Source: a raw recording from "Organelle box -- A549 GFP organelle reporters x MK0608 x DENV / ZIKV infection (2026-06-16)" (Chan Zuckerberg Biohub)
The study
Live A549 human lung adenocarcinoma cells carrying a GFP organelle marker and an mCherry virus reporter are filmed with or without dengue or Zika virus, in DMSO vehicle or MK-0608, an inhibitor of viral genome replication. The collection allows these conditions to be compared; this field was not chosen for what it shows.

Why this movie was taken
It is one of 16 fields of the Zika virus plus 30 uM MK-0608 well. Top left: GFP-G3BP1, a stress granule marker (maximum projection, perhaps not the cells' whole depth). Top right: label-free phase, one plane. Bottom left: mCherry pAL17, a Zika translocation sensor; from general knowledge, such sensors are anchored in the endoplasmic reticulum and move into the nucleus once cut by the viral protease. Bottom right: merge, GFP green, mCherry magenta. Spinning-disk confocal, 0.353 µm per pixel, four frames at 0, 6, 12 and 18 h after the first; filming began a few hours after virus addition, dose not given. Gamma 0.7, fixed contrast; bright parts can saturate. No bleaching, drift or focus correction. Cells can move, divide or detach unseen between frames.

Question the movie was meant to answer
With virus and inhibitor both present, do the distributions of G3BP1 and the sensor change over 18 h, and in which cells?

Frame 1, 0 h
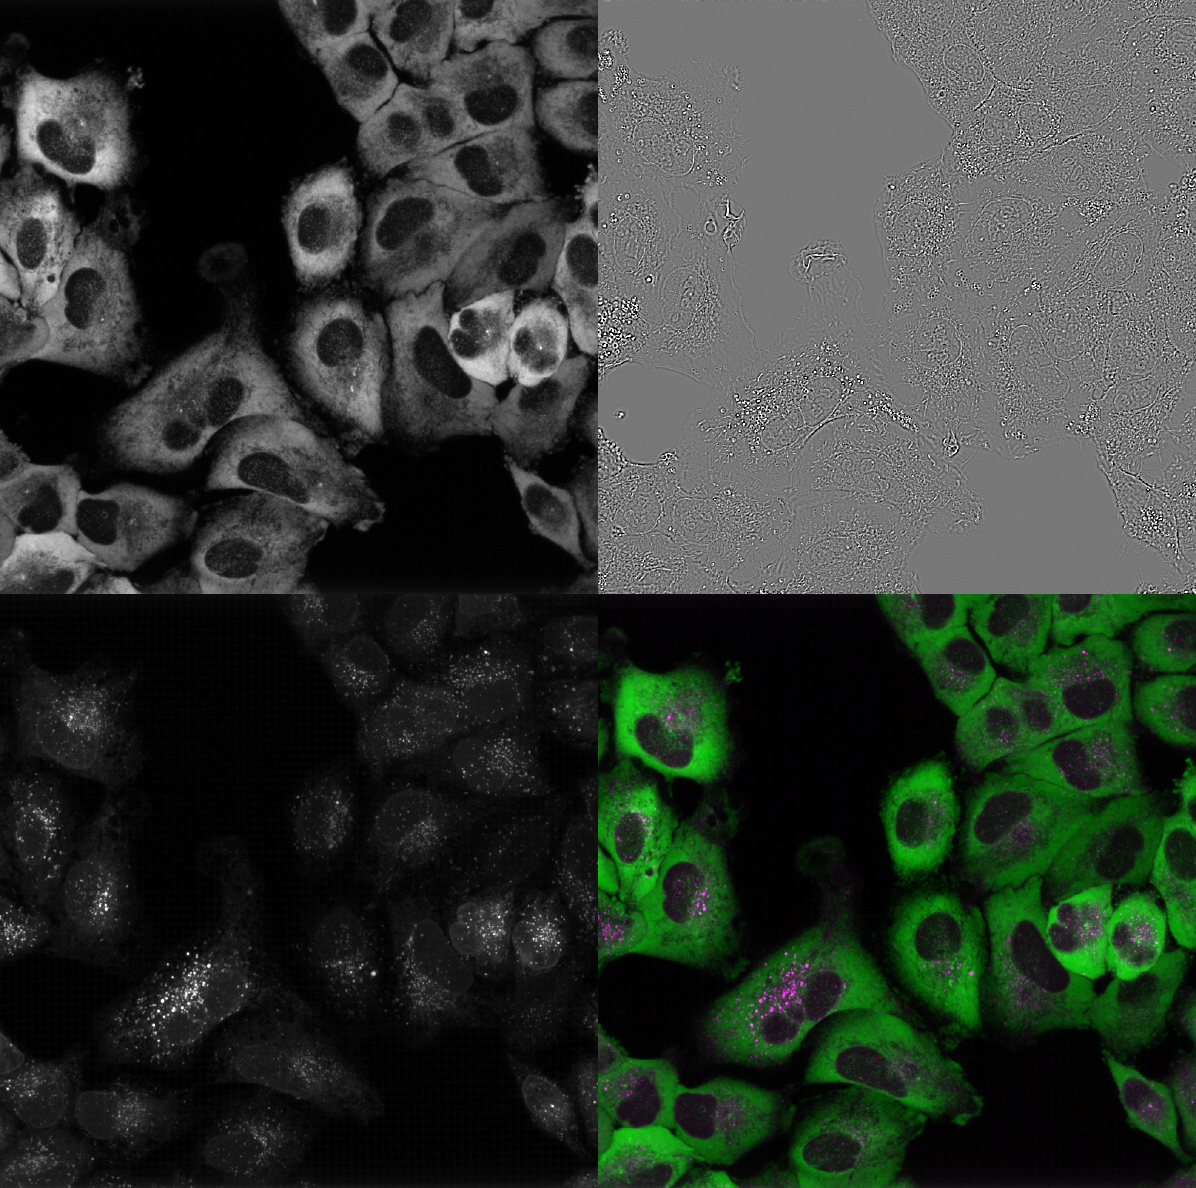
These A549 cells are at rest with respect to stress: GFP-G3BP1 fills the cytoplasm evenly, is largely excluded from nuclei, and forms no clear stress granules. G3BP1 normally circulates as a soluble RNA-binding protein. When translation initiation stalls, for instance after PKR senses double-stranded viral RNA, it condenses with released mRNA into granules, though Zika is known to restrain this response (PMC6613768).

The sensor reads a different step. Zika RNA must be translated before NS2B-NS3 protease can cut it and free mCherry to enter the nucleus. MK-0608 should block the polymerase from amplifying that RNA, leaving only incoming genomes to make protease, so the test is whether either reporter still shifts.

So far the sensor is intact: mCherry outlines nuclear envelopes and a faint cytoplasmic network, as an ER-anchored protein should, and no nucleus is filled. Brighter puncta cluster beside nuclei, densest in a large binucleate cell. Uninfected cells carry them too, so they are not a viral effect; they are probably mCherry that resists degradation in lysosomes.

The cells form loose islands with open gaps. Two compact, G3BP1-bright neighbours with indented nuclei may be recent daughters, their brightness reflecting thickness as much as expression. Nothing here shows which cells took up virus.

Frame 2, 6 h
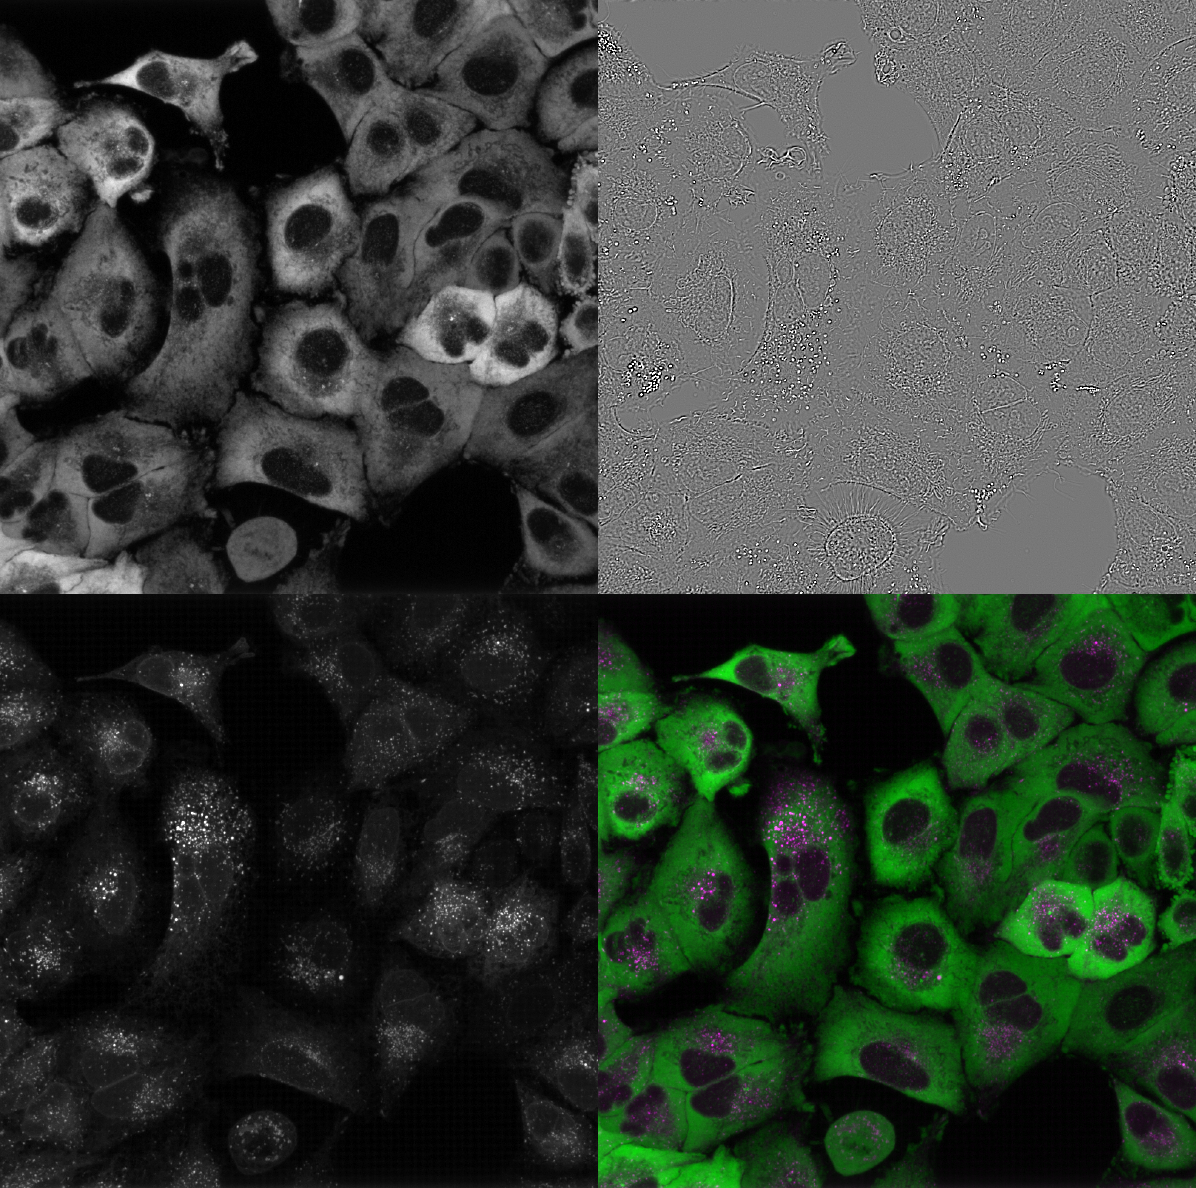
Neither reporter has switched: G3BP1 stays diffuse, with only a few tiny foci and no clear stress granules, and mCherry still outlines nuclear envelopes without filling any interphase nucleus. This does not yet credit the drug. In a Zika-infected field without it the sensor and G3BP1 are equally quiet at 6 h, so protease and viral RNA have probably had too little time to build up.

The cells remain motile and cycling. They have spread into the gap, where one bright cell is stretched out with a protruding front. The puncta-rich cell, apparently the same one, is now elongated with its puncta gathered on one side of its nuclei. A small third nuclear compartment, probably a micronucleus, makes "binucleate" an undercount.

Near the lower edge, a cell has rounded up on radiating retraction fibres. G3BP1 now fills it except for a faint central bar, probably the chromosomes on the metaphase plate: once the nuclear envelope breaks down, cytosolic protein mixes freely, so this is not stress. Its mCherry puncta ring the chromosome-spindle region.

The bright pair has spread yet stays bright, favouring high expression over thickness. Their nuclei remain lobed, so nuclear shape is weak evidence of recent division.

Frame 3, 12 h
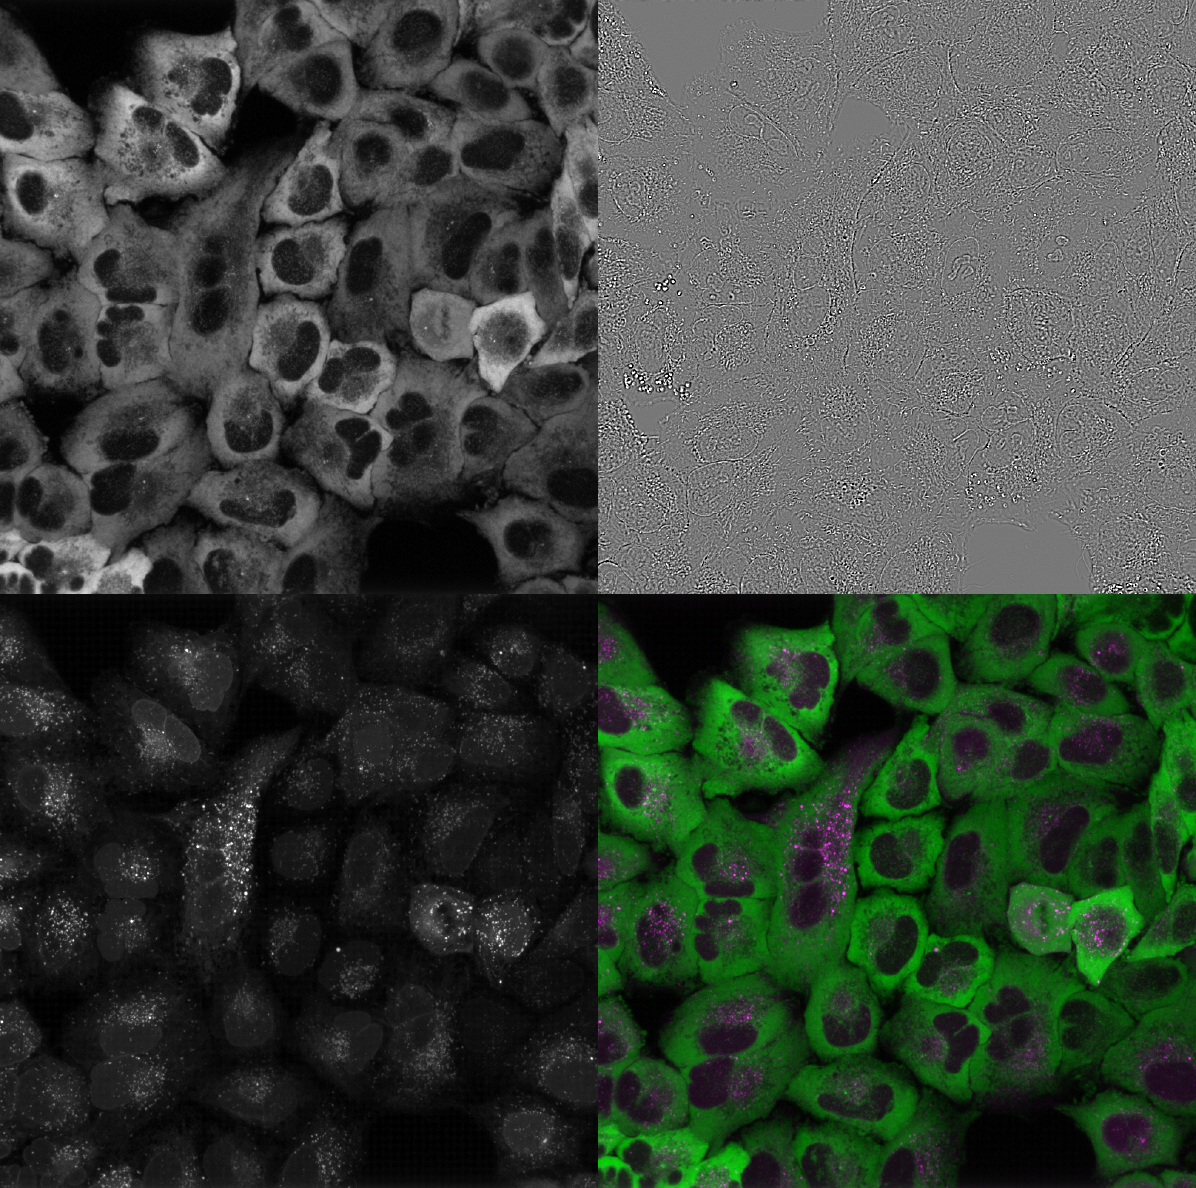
Cell division dominates this interval, with at most the first sign of sensor release. The two broad cells beside the puncta-rich cell have apparently each divided, since four smaller cells of similar G3BP1 brightness now stand there, and a bright mCherry punctum seems to have passed to just one daughter. To the left, two cells face each other with lobed nuclei where one large cell lay, probably another division. The rounded cell is gone, presumably having exited mitosis.

One of the bright pair is now apparently in metaphase: G3BP1 fills its interior except for a dark chromosome band. Its mCherry surrounds the spindle region in strands and puncta, as membranes would; with no nucleus, it cannot be scored for cutting.

G3BP1 stays diffuse elsewhere. In some cells, including the four smaller ones, the nuclear rim has given way to smooth nuclear mCherry about three times the surrounding signal, more than any nucleus showed at 6 h. A few uninfected nuclei look similar, so this early shift is tentative. A Zika field without drug already has many filled nuclei and dense granules, so this treated field lags well behind it.

G3BP1-free holes in two bright upper cells are probably vacuoles. Continued proliferation argues against widespread toxicity.

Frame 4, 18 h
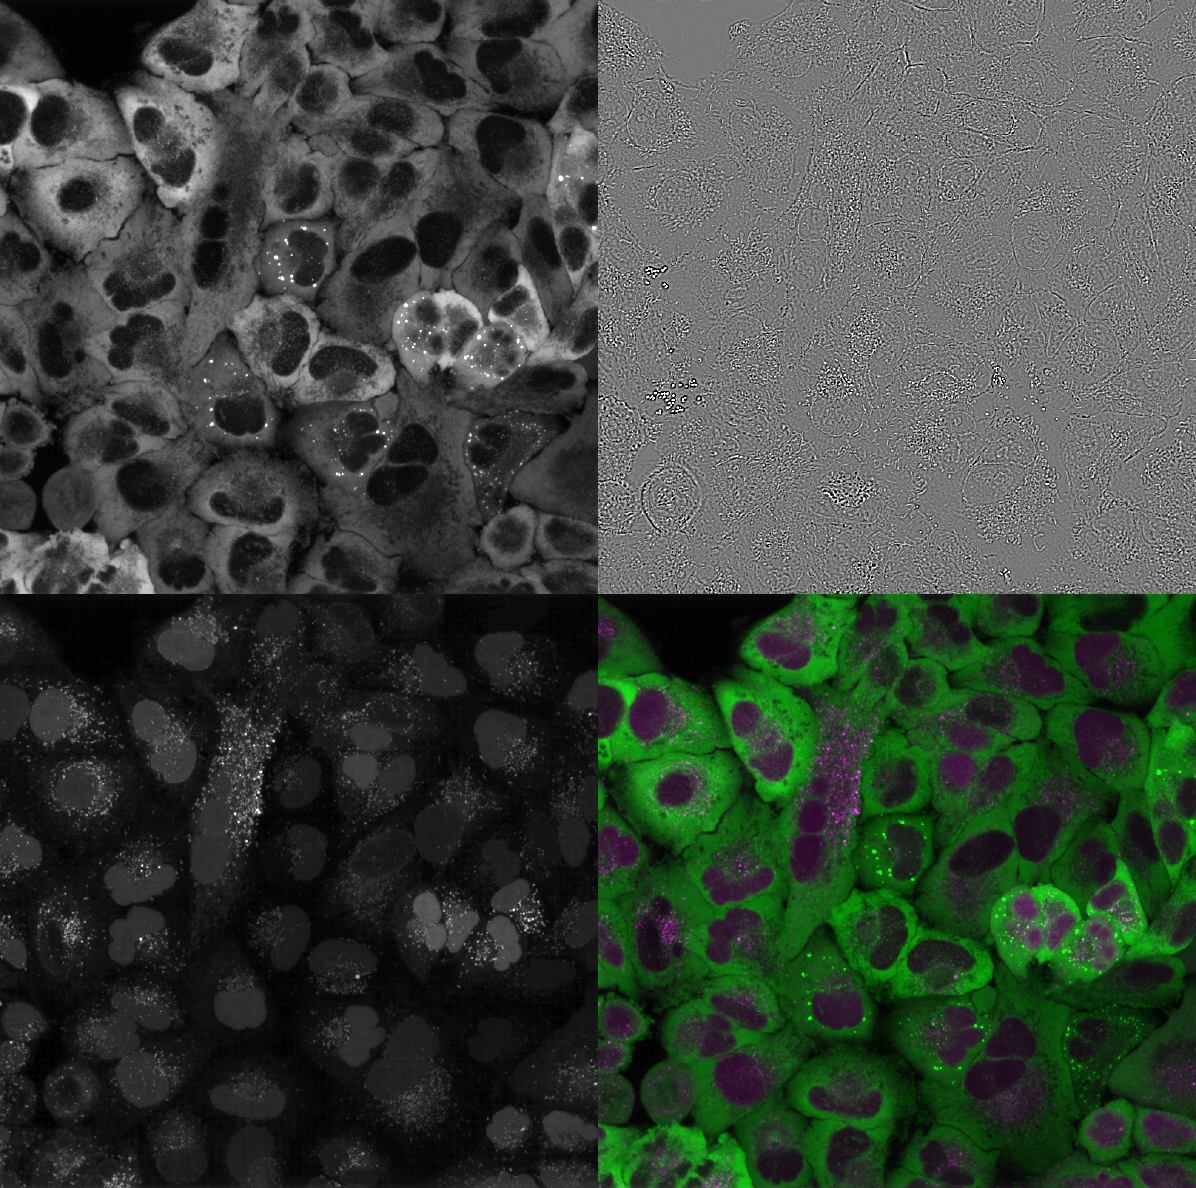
Infection has now probably declared itself in both reporters, despite the drug. Seven or eight cells, mostly clustered, have condensed G3BP1 into bright cytoplasmic granules absent at 12 h. In one of the four smaller cells beside the puncta-rich cell, the G3BP1 between granules has dimmed by over a third, as expected if granules draw on the soluble pool. Stalled translation through PKR is the likely cause: in A549 cells Zika drives PKR-dependent eIF2α phosphorylation after 12 h, peaking near 24 h (PMC10653888).

The sensor has shifted more widely. Smooth mCherry replaces the nuclear rim in many cells, and about half of nuclei exceed their surroundings by 2.5-fold. Uninfected cells given the same drug do neither at 18 h, which makes Zika protease the best explanation and drug or reporter build-up unlikely. Even dim granule-bearing cells have nuclei brighter than their own cytoplasm, so low absolute signal there probably reflects low expression. Many shifted cells lack granules.

The puncta-rich cell's nuclei have filled too. Both bright cells have apparently divided, since four bright cells stand in their place, two with granules and all with mCherry-rich nuclei. Two rounded cells at the lower left are probably in mitosis, so cycling continues.

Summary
These A549 cells report two steps of infection. Soluble G3BP1 condenses into stress granules when translation initiation stalls, and the sensor should release mCherry to nuclei when Zika protease cuts it. MK-0608 should limit both by blocking genome amplification.

At 0 and 6 h, G3BP1 was diffuse and the sensor sat on nuclear envelopes and ER, with extra puncta, probably lysosomes. The cells spread into gaps, and one rounded up, probably in metaphase. By 12 h several cells had apparently divided and another was in metaphase. G3BP1 stayed diffuse, while a few nuclei held smooth mCherry, perhaps the start of the later shift.

By 18 h seven or eight cells had formed G3BP1 granules, and about half of nuclei were filled with mCherry. Rounded cells and the denser layer suggest that growth continued. Uninfected cells, with or without drug, showed neither change, so viral activity escaping the drug is the likely cause. A Zika field without drug made both changes by 12 h.

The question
Largely answered for this field. Both distributions changed, mainly between 12 and 18 h. G3BP1 formed granules in a minority: one of the four smaller cells beside the puncta-rich cell, two of the four G3BP1-bright cells, and several others near them or at the right edge. Nuclear mCherry rose across the field, most strongly in the bright cells, and also in granule-bearing cells whose absolute signal was low. The share of nuclei at least 2.5 times brighter than their surroundings was zero at 0 and 6 h, 12% at 12 h and about 49% at 18 h. At 18 h it was 6% or less in three uninfected fields, and about 20% in another field of this well, which also had a few granule-bearing cells. The untreated Zika field reached 40% at 12 h with far more granules. This fits delay and partial restraint by MK-0608 rather than complete block, but rests on one well per condition and few fields. Which cells were infected was not stained.

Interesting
1. The sensor shift ran ahead of granules. All four small, apparently related cells had nuclear mCherry above their cytoplasm, yet only one formed granules. Protease may appear before viral RNA crosses a PKR threshold, or Zika may hold granules back. The difference is clear; the kinship is less so. Frequent imaging to trace lineages, then staining for double-stranded RNA, NS3 and phosphorylated eIF2α, would test this.

2. Many cells have lobed or multiple nuclei, including apparent daughters at 12 h. Uninfected fields with and without drug contain them too, so neither virus nor drug is needed; chromosome missegregation or failed cytokinesis in this cell line is a likely source. A DNA label filmed every few minutes across conditions would show whether infection adds to it.

3. The puncta-rich cell remained undivided while its neighbours apparently divided, and its nuclei filled with mCherry only between 12 and 18 h. It may have left the cycle with a large lysosomal load; I am moderately sure it is the same cell. A lysosome dye and a cell-cycle reporter would test this.

